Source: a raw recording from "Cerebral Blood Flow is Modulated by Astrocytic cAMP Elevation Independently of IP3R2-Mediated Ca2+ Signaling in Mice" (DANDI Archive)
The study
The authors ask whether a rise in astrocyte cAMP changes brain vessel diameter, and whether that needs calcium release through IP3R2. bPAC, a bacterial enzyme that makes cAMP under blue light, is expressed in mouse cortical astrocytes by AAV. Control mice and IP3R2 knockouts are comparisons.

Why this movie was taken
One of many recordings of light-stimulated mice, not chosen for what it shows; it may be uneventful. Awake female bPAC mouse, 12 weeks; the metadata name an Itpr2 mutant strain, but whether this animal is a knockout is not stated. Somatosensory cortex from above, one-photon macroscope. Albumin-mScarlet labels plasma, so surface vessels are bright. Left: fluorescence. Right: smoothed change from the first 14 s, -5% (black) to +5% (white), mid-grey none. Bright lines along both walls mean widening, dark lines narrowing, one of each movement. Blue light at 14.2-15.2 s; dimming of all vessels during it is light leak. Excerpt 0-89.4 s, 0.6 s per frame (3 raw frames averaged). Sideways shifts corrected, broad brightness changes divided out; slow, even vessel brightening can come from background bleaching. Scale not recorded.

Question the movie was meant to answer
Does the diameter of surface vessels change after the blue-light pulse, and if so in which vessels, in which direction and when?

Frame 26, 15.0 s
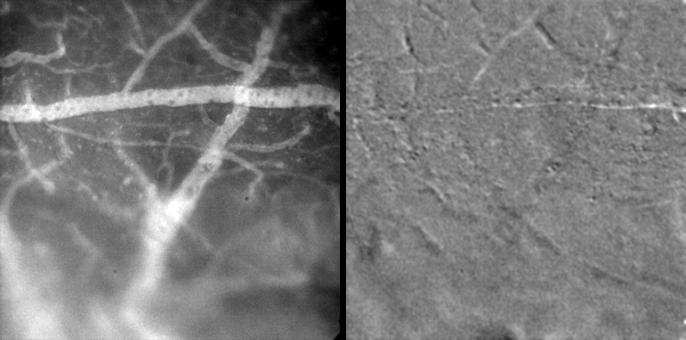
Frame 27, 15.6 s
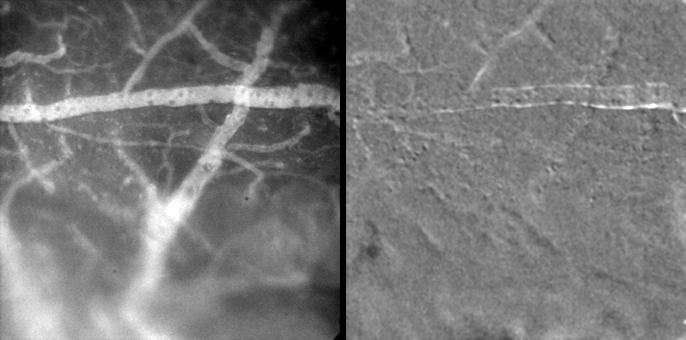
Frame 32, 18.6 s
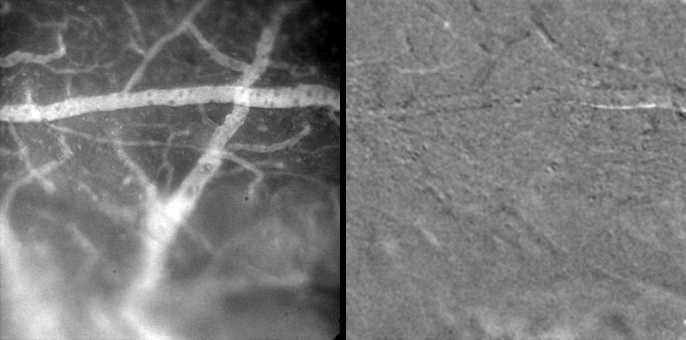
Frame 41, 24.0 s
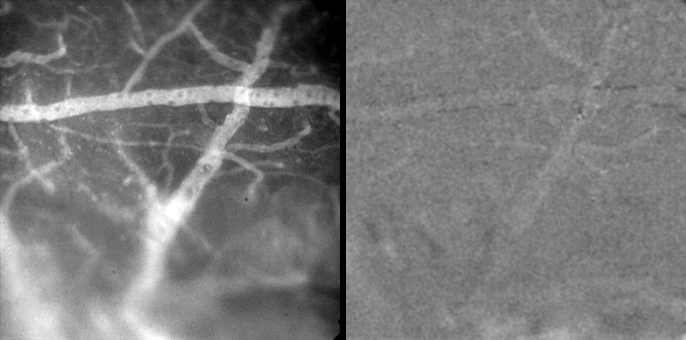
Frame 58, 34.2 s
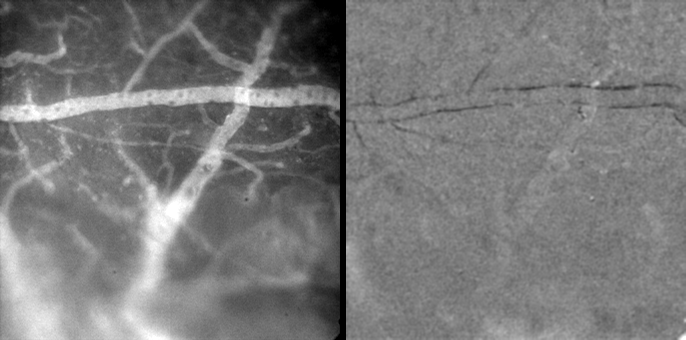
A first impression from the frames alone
Three releases of tone each coincide with uneven tissue shift, at roughly 15-17, 46-51 and 83-85 s. Frames: widening after the flash, recovery from the long constriction and the late overshoot all come with one-sided bright or dark marks on small vessels and a bright lower-wall stretch. Only the first follows light. Spacing is about 33-35 s, but three events cannot establish a rhythm. Known: movement and arousal shift the brain and dilate pial arterioles. Inference: the apparent light response may be one member of a series of behavioural events, with constriction filling the quiet periods between them.

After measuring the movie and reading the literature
Brain artery often widens when tissue jolts
In this awake mouse two of three artery widenings, one after the blue light and one about 68 seconds later, came with a jolt of the tissue, and across six recordings 8 of 19 jolts came with unusually large widening, including one after light in an unmodified control mouse, so startle or fidgeting is likely but was not recorded.

What is missing comes first: no wheel, pupil or face record was available, and frames are 0.6 s averages. That movement caused the widenings, and which came first, is untested.

The long vessel behaves like a pial artery: its side branch widens and narrows with it (r 0.77 in quiet frames), while the crossing vein barely changes. Calibre peaked at +4.3% at 16.2 s, stayed near -3% for most of the next minute with a partial recovery at 46-51 s, and peaked again at +2.5% at 84.6 s.

The claim that all three relaxations come with uneven tissue shift holds for 2 of 3. Shift away from the artery is strong at 15.0-18.6 and 82.8-84.0 s, with similar fields (r 0.79). At 46-51 s it reaches only z 2.8, where a quarter of the light-event field would have given 5.2. Another shift at 4.8-6.6 s accompanies a modest widening, so a 33-35 s rhythm is not supported. Within this movie only the 84 s rise ranks in the top 10%; the light rise ranks 15%, the 5 s rise 20%.

Across six movies, 8 of 19 shift episodes had a top-10% widening, against about 2 expected, and 12 of 30 widening peaks followed a shift, against about 3.5. Yet 4 of 19 shifts brought no widening and 18 of 30 peaks had no shift. Vessels were chosen after an earlier look at their traces. The association is real but loose. In the one control mouse the pulse was followed by shift and a +6.6% arterial peak; in a second session of the main animal it evoked neither. rec_16130373 dilated for tens of seconds without light-locked shift.

Could processing produce it? Uniform shift and blur move the artery measure by under 0.1%. Warping by the measured field gives up to 0.86%, about a fifth of the light peak, though that field may contain real widening. Sub-pixel registration residue may shape the one-sided wall marks. The excerpt cannot test longer patterns.

My inference, about 70%, is startle at the pulse and later fidgeting. Direct photodilation (PMC5290324) or some cAMP effect remains possible for the light event.

This is already known: in a similar awake preparation control arterioles widened as much as receptor-expressing ones, attributed to startle (PMC10487464), and fidgeting drives arterial dilation (PMC8802326). Only the shift readout is left as new. The source paper's text was not found; its record lists startle as a comparison.

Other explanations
1. Ordinary vasomotion or arousal change without gross movement: best for 46-51 s and the small maxima (about 75% for those); for the light and 84 s events it would leave the shift a coincidence (about 10%).
2. bPAC/cAMP dilation: about 10% as main cause of the 15-17 s transient, because it is over by about 18.6 s and the one control shows a similar transient. Knockout status is unknown. rec_16130373, dilating for tens of seconds without light-locked shift, looks more like an enzyme response (inference).
3. Direct photodilation (PMC5290324): about 10% for the light event; cannot explain 84 s or 5 s. Light dose here is unknown.
4. Image artefact: rejected as the whole cause of calibre change, not as a contributor.
5. A 33-35 s rhythm: not supported; clear shift episodes at about 5, 16 and 84 s.
6. Dilation itself displacing tissue: not excluded. Artery tiles were removed and 46-51 s gives little shift, which speaks against it, but calibre was already rising at 15.0 s.

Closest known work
Nearest: PMC10487464 (opened at passages). Similar preparation (albumin-mScarlet, macroscope, thinned skull over somatosensory cortex, awake mice, blue LED). Arterioles widened in Optoa1AR mice (14.5%) and similarly in controls (17.9%); the authors attribute this to visual sensing of the LED and startle. Same: light-locked arterial widening without the actuator. Differs: another actuator, 3 s light, larger change, no tissue-shift readout in the passages read. Left as new: only the use of residual tissue shift as a movement trace in these recordings.
PMC8802326 (opened at passages): fidgeting, twitches and whisking drive arterial dilation and much of spontaneous vasomotion; uses dedicated behaviour sensors.
PMC5290324 (opened at passages): blue light alone dilates surface arterioles, not veins, in anaesthetised naive mice; does not explain the later event.
PMC7318612 (abstract only): motion artefacts and their correction in behaving mice.

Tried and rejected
Three events with equal shift: rejected for 46-51 s. Rhythm: rejected. Whole calibre signal from shift, blur, warp or brightness: rejected, with up to about a fifth possibly warp. Common apparatus event at 67-69 s, suggested by raw shift peaks in all five other movies: after drift removal z passes 4 there in two and 3 in four; cause unresolved. Whole-trace correlation with shift was significant in 3 of 17 vessels in five movies (r 0.51, 0.37, 0.15), about 1 expected by chance, and not in rec_16130364 or rec_16130373. Dust tracking shows slow drift and a transient at the light, too noisy for lag. Cross-correlation is broad at 0 to +0.6 s.
Processing: 3-frame averaging blurs order; registration leaves sub-pixel residue; brightness division does not alter the wall fit for uniform scaling; the excerpt covers raw frames 255-704 of 1600, so longer patterns are unseen.

